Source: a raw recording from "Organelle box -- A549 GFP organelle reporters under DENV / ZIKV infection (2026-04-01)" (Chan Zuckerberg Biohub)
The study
Live human lung adenocarcinoma A549 cells, each well carrying one GFP-tagged organelle marker (SEC61B, TOMM20, EEA1 or CLTA), are filmed uninfected or after adding Dengue or Zika virus, with two replicate wells per condition.

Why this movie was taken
It is one of 17 Zika fields with the CLTA marker (wells D5 and D6), part of a collection for comparing organelles across infection conditions; it was not chosen for what it shows. This is well D5. Left: GFP-CLTA, marking clathrin-coated vesicles, as the archive's maximum projection, which may not span the cells' depth; gamma 0.7, fixed contrast, brightest parts can saturate. Right: label-free phase, one plane, reconstructed from brightfield. Spinning-disk confocal, 0.352 µm per pixel. There are only 4 frames, at 0, 6, 12 and 18 h after the first; filming began a few hours after virus was added, dose not given. Cells can move, divide or detach unseen between frames. No channel shows which cells are infected; predicted nucleus and membrane channels are not shown. No correction for bleaching, drift or focus was added. Fields of one well may overlap and are not independent replicates.

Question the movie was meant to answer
Does the clathrin marker's distribution or the cells' appearance change over 18 h in the Zika-virus wells, and does any change differ from uninfected and Dengue-virus wells?

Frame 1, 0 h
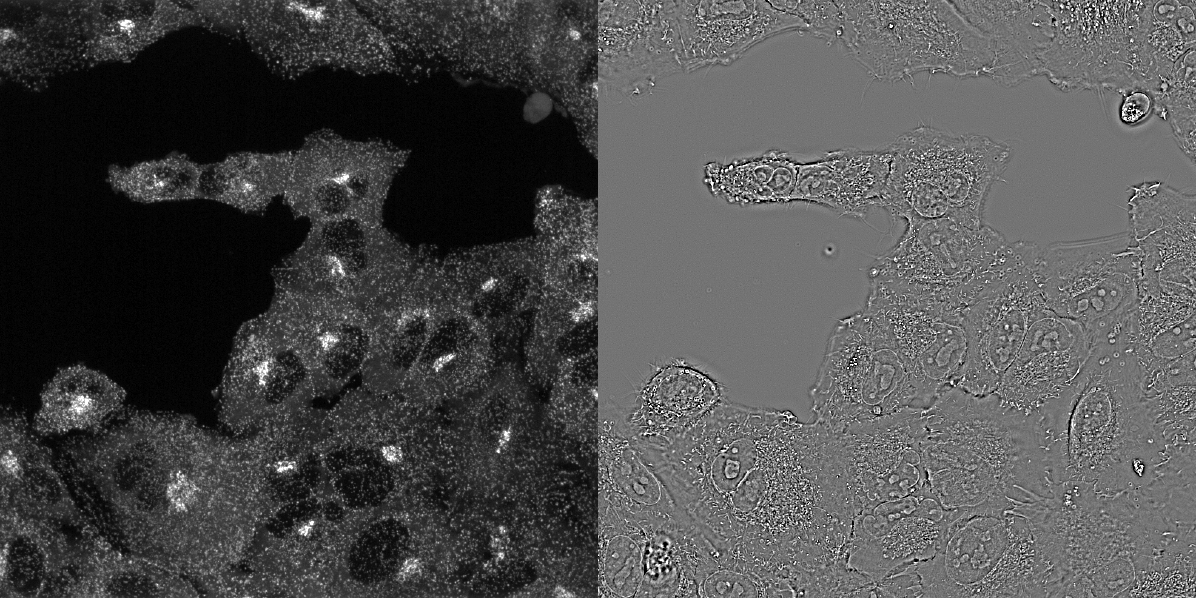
These A549 lung epithelial cells carry GFP-CLTA, the clathrin light chain, which reports where clathrin coats assemble. Light chains bind heavy chains, forming cages that help shape vesicles at the plasma membrane for endocytosis and at the trans-Golgi network and endosomes for sorting; the coats then come apart and return to a cytosolic pool. All three pools seem visible here: fine puncta scattered out to the cell margins, a dense cluster beside most nuclei that is probably trans-Golgi and recycling endosomes, and a diffuse haze excluded from the nuclei.

In other work, Zika virus enters largely by clathrin-mediated endocytosis, replicates on ER membranes and matures through the Golgi. Because filming began hours after virus addition, the first wave of entry has probably passed, so the experiment mainly probes whether later infection disturbs trafficking or cell health.

At this point most cells look healthy: they are spread in a sheet with intact nuclei and nucleoli, around a cell-free gap into which a strand of joined cells extends. The more compact cells have denser puncta, probably because they are thicker. One small rounded cell by the upper sheet has diffuse GFP without resolved puncta and may be dying, but nothing shows whether it, or any neighbour, is infected.

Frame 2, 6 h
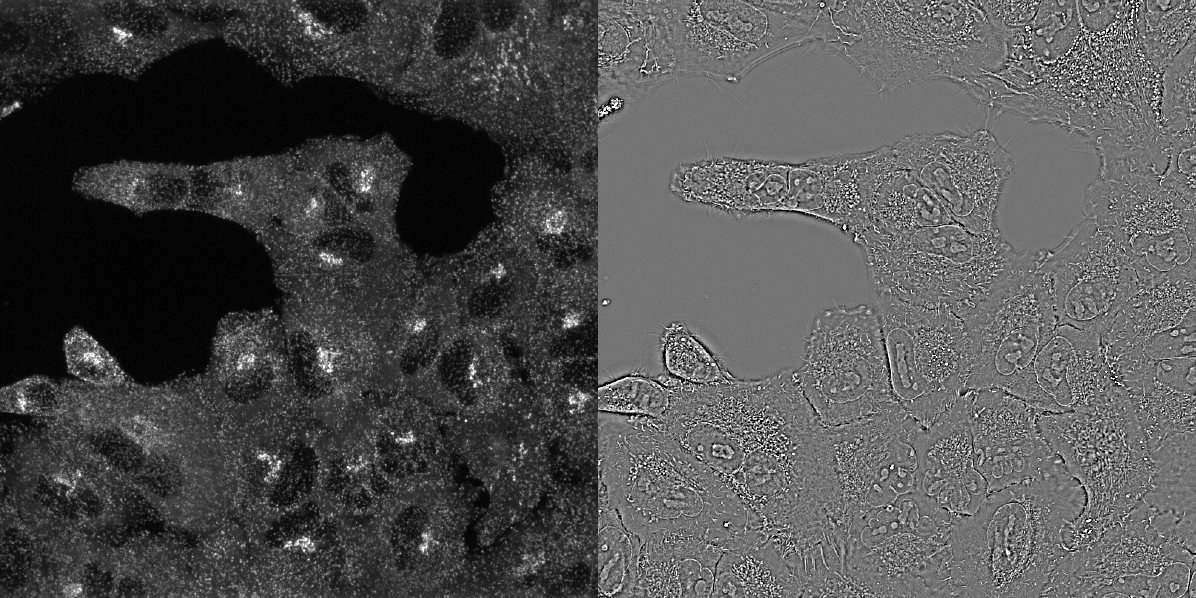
The cells are migrating, spreading and probably dividing into the free space, and their clathrin organisation is largely intact. The visible gap falls from about 14,100 to 10,300 µm². The upper and right-hand sheets have joined, closing one side, while the strand has broadened and its tip has advanced about 13 µm; actin-driven protrusion at free edges is probably doing this. In the strand's wide part, the upper cell at 0 h had one clathrin cluster beside a round, mottled nucleus and a smaller nuclear lobe. Two cells now lie there side by side, each with its own nucleus and cluster and with a border between them. That fits a division better than an arrival, although it was not filmed. Small extra nuclear bodies beside the pair may be micronuclei from uneven chromosome segregation. Two small cells also sit where one compact cell stood at the lower edge; division or migration could explain either.

GFP-CLTA still marks scattered puncta and a juxtanuclear cluster in most cells, so coats continue to assemble at both sites. The cluster looks looser and dimmer in the large binucleate cell at lower left. In an upper-right cell packed with granules and bordering two adjacent nuclei, brighter puncta are dispersed. Spreading, reorganised Golgi or a focus change could each do this, so neither identifies infection. The rounded cell at the upper sheet is gone from that spot, perhaps detached, but its fate was not captured.

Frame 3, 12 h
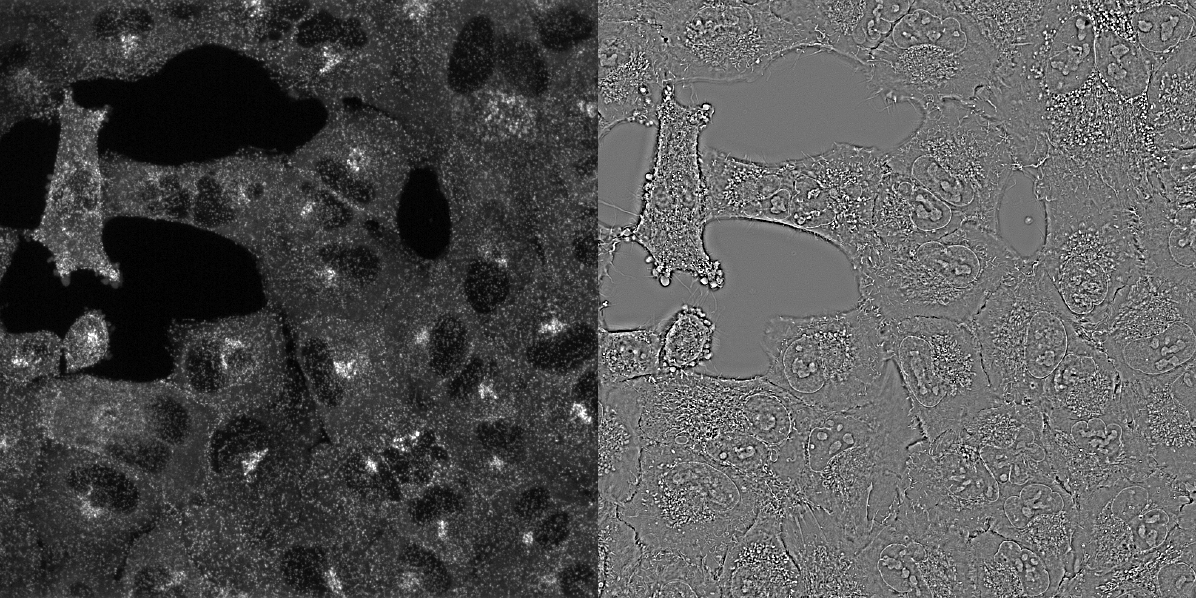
The sheet keeps closing the gap, now about 5,900 µm², while two cells at its edge show prominent surface blebbing. The strand's wide part has met the upper sheet, and the pocket to its right has shrunk to a small oval, consistent with continued protrusion and junction formation. A tall cell now stands across the strand's tip and reaches the upper sheet. The strand still holds at least two nuclear regions behind it, so this cell probably migrated in, though a rearranged tip cell is possible.

Blebs crowd the tall cell's corners and stud the small compact cell. They carry faint, mostly diffuse GFP-CLTA, as expected when cytosol fills membrane detached from its cortex. In other work, blebs form in migrating, spreading and dividing cells as well as dying ones [PMC6391022]. Here, the strand's own tip cell had a knobbly, blebbed margin at 0 h that was smoother at 6 h, so blebbing alone does not mark these cells as dying. The tall cell has dense puncta but no clear juxtanuclear cluster; the compact cell keeps its cluster.

Elsewhere, most clusters persist. In the large binucleate cell at lower left the cluster has faded further, from about 3.6 times the cell's own haze at 0 h to 3.0 at 6 h and 2.0 now. This makes a momentary focus change less likely and suggests that its trans-Golgi or endosomal coats are dispersing or that the cell is thinning. Both nuclei of the upper-right cell are now in view, with bright puncta still spread beneath them. Infection status is still unknown.

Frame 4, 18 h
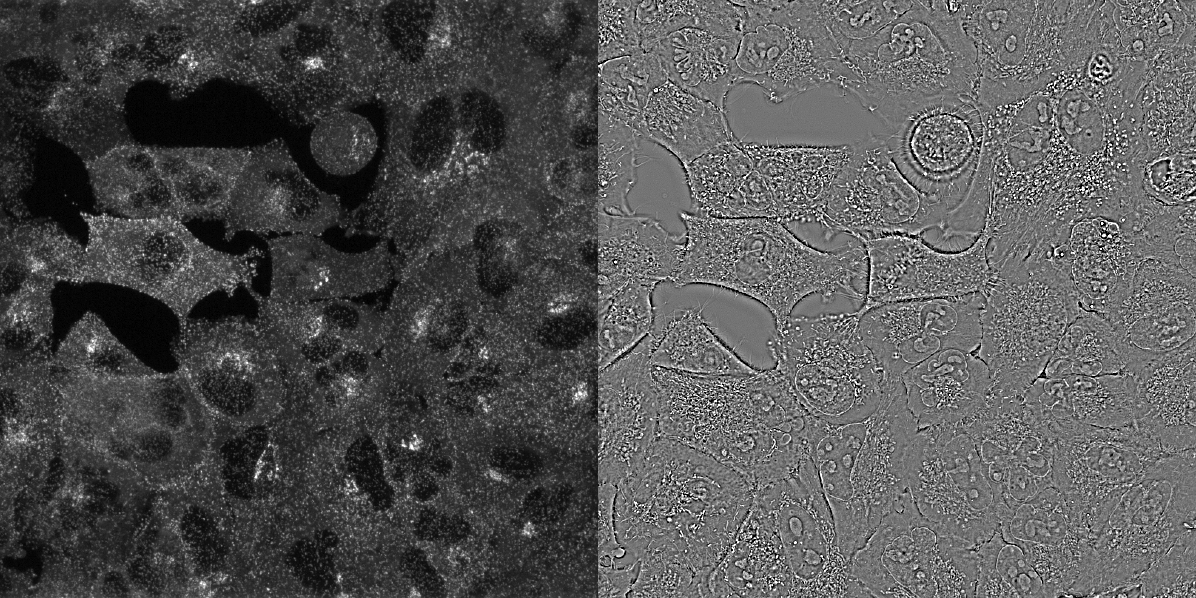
The sheet has broken the remaining gap into smaller pockets totalling about 2,950 µm², and two of its cells are probably in mitosis. One has rounded into a smooth sphere about 25 µm across, held by a halo of retraction fibres. Its GFP-CLTA haze fills the whole cell with no dark nucleus, as expected once the nuclear envelope has broken down, and its brightest puncta lie to one side instead of in a compact cluster. Its neighbour has pulled in to taut, concave edges and also shows no dark nucleus, although the cell at that site had one at 12 h. A band of coarse clumps, dim in GFP-CLTA and flanked by brighter haze, crosses it. This resembles chromosomes lined up on a spindle, which binds clathrin light chain in other cells [PMC2994903]; simple retraction remains possible. The new spaces around both cells are therefore probably mitotic withdrawal from their neighbours. The oval pocket, meanwhile, has filled.

The two blebbing cells appear to have survived. The compact cell has probably become the spread, triangular cell at the lower edge, with its juxtanuclear clathrin cluster intact. The tall cell, identified tentatively by its dense puncta and lack of a clear cluster, now lies across the gap and has lost most of its blebs. Recovery and spreading make apoptosis less likely and favour reversible contraction, as in migration or respreading after division.

Most other cells keep puncta and clusters, but the lower-left binucleate cell's cluster has almost faded into its haze. A small refractile, granular body without clear GFP beside the upper-right binucleate cell may be a dead cell's remnant. This field shows no sheet-wide clathrin collapse or cell loss; any Zika-specific effect still requires comparison with the control wells.

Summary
Clathrin light chain, reported here by GFP-CLTA, cycles between a cytosolic pool and coats that shape vesicles at the plasma membrane, trans-Golgi network and endosomes. At 0 h, A549 cells show scattered puncta, compact juxtanuclear clusters and a diffuse haze, bordering a cell-free gap of about 14,100 µm². By 6 h (10,300 µm²), the upper and right-hand sheets have joined, and the strand crossing the gap has broadened, probably with one cell dividing in it. By 12 h (5,900 µm²) the strand meets the upper sheet, while a tall cell and a compact cell bleb at the gap's edge. By 18 h (2,950 µm²) the remaining space is broken into pockets, and both blebbing cells, if correctly matched, have spread again. One cell has rounded and a neighbour has pulled in, both probably in mitosis. Migration, spreading and probably division close the gap, with local withdrawal. Many cells keep assembling coats throughout, although clusters become dimmer and less compact by 18 h.

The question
The movie answers this partly. The cells' appearance clearly changes: they fill the gap (0 to 18 h), two bleb (12 h), and two probably enter mitosis (18 h). Clathrin distribution changes in individual cells: the cluster fades steadily in the large lower-left cell, and bright puncta lie dispersed in an upper-right cell from 6 h onward. Across the field, bright clusters shrink from about 3.3 to 2.4% of cell area while the typical haze stays level, so uniform bleaching is not the main explanation; thinner, more crowded cells or focus could contribute. This decline does not appear specific to Zika: it also occurred in one field from each of two uninfected wells (3.4 to 2.3% and 4.1 to 2.3%), one Dengue field (3.2 to 1.5%) and two other Zika fields (3.8 to 2.1% and 3.5 to 2.0%). Gaps also shrank in all of these. Rounded or blebbing cells appear in an uninfected field and in the Dengue field. With so few fields and infected cells unmarked, a subtle or single-cell Zika effect is not excluded. In other work, Zika and Dengue dispersed the Golgi of Vero and BHK-21 cells by 48 h [PMC8648732], and wild-type A549 cells resisted low-dose Zika killing for six days [PMC7349056], so a mild phenotype here would not be surprising.

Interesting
1. A large upper-right cell, apparently binucleate and with both nuclei in view from 12 h, has bright puncta dispersed beside its nuclei from 6 h onward; the lower-left binucleate cell instead loses its cluster, from about 3.6 times its own haze at 0 h to 1.5 at 18 h. Their Golgi or endosomes may be reorganised by infection, failed cytokinesis or spreading. The patterns are fairly certain; the cause is not. Co-staining for TGN46, EEA1 and Zika envelope protein, compared with uninfected binucleate cells, would test this.

2. The tall cell at 12 h has dense puncta without a clear cluster, and its probable successor at 18 h has lost most blebs. This suggests reversible contraction, possibly with altered coat turnover. Confidence is moderate to low because the cell was matched across six hours. Imaging every few minutes with a caspase reporter and membrane dye would help.

3. At 18 h the rounded cell and its taut neighbour both lack a dark nucleus. The neighbour carries a GFP-dim band flanked by brighter haze, resembling a chromosome plate in a spindle; a cell in the Dengue field looks similar. In other cells, clathrin light chain sits on the spindle [PMC2994903] and clathrin-mediated endocytosis shuts down in early mitosis [PMC3924242]. Mitosis is probable in both, less certain in the neighbour. DNA and tubulin labels with rapid z-stacks would distinguish division from retraction, detachment or death.

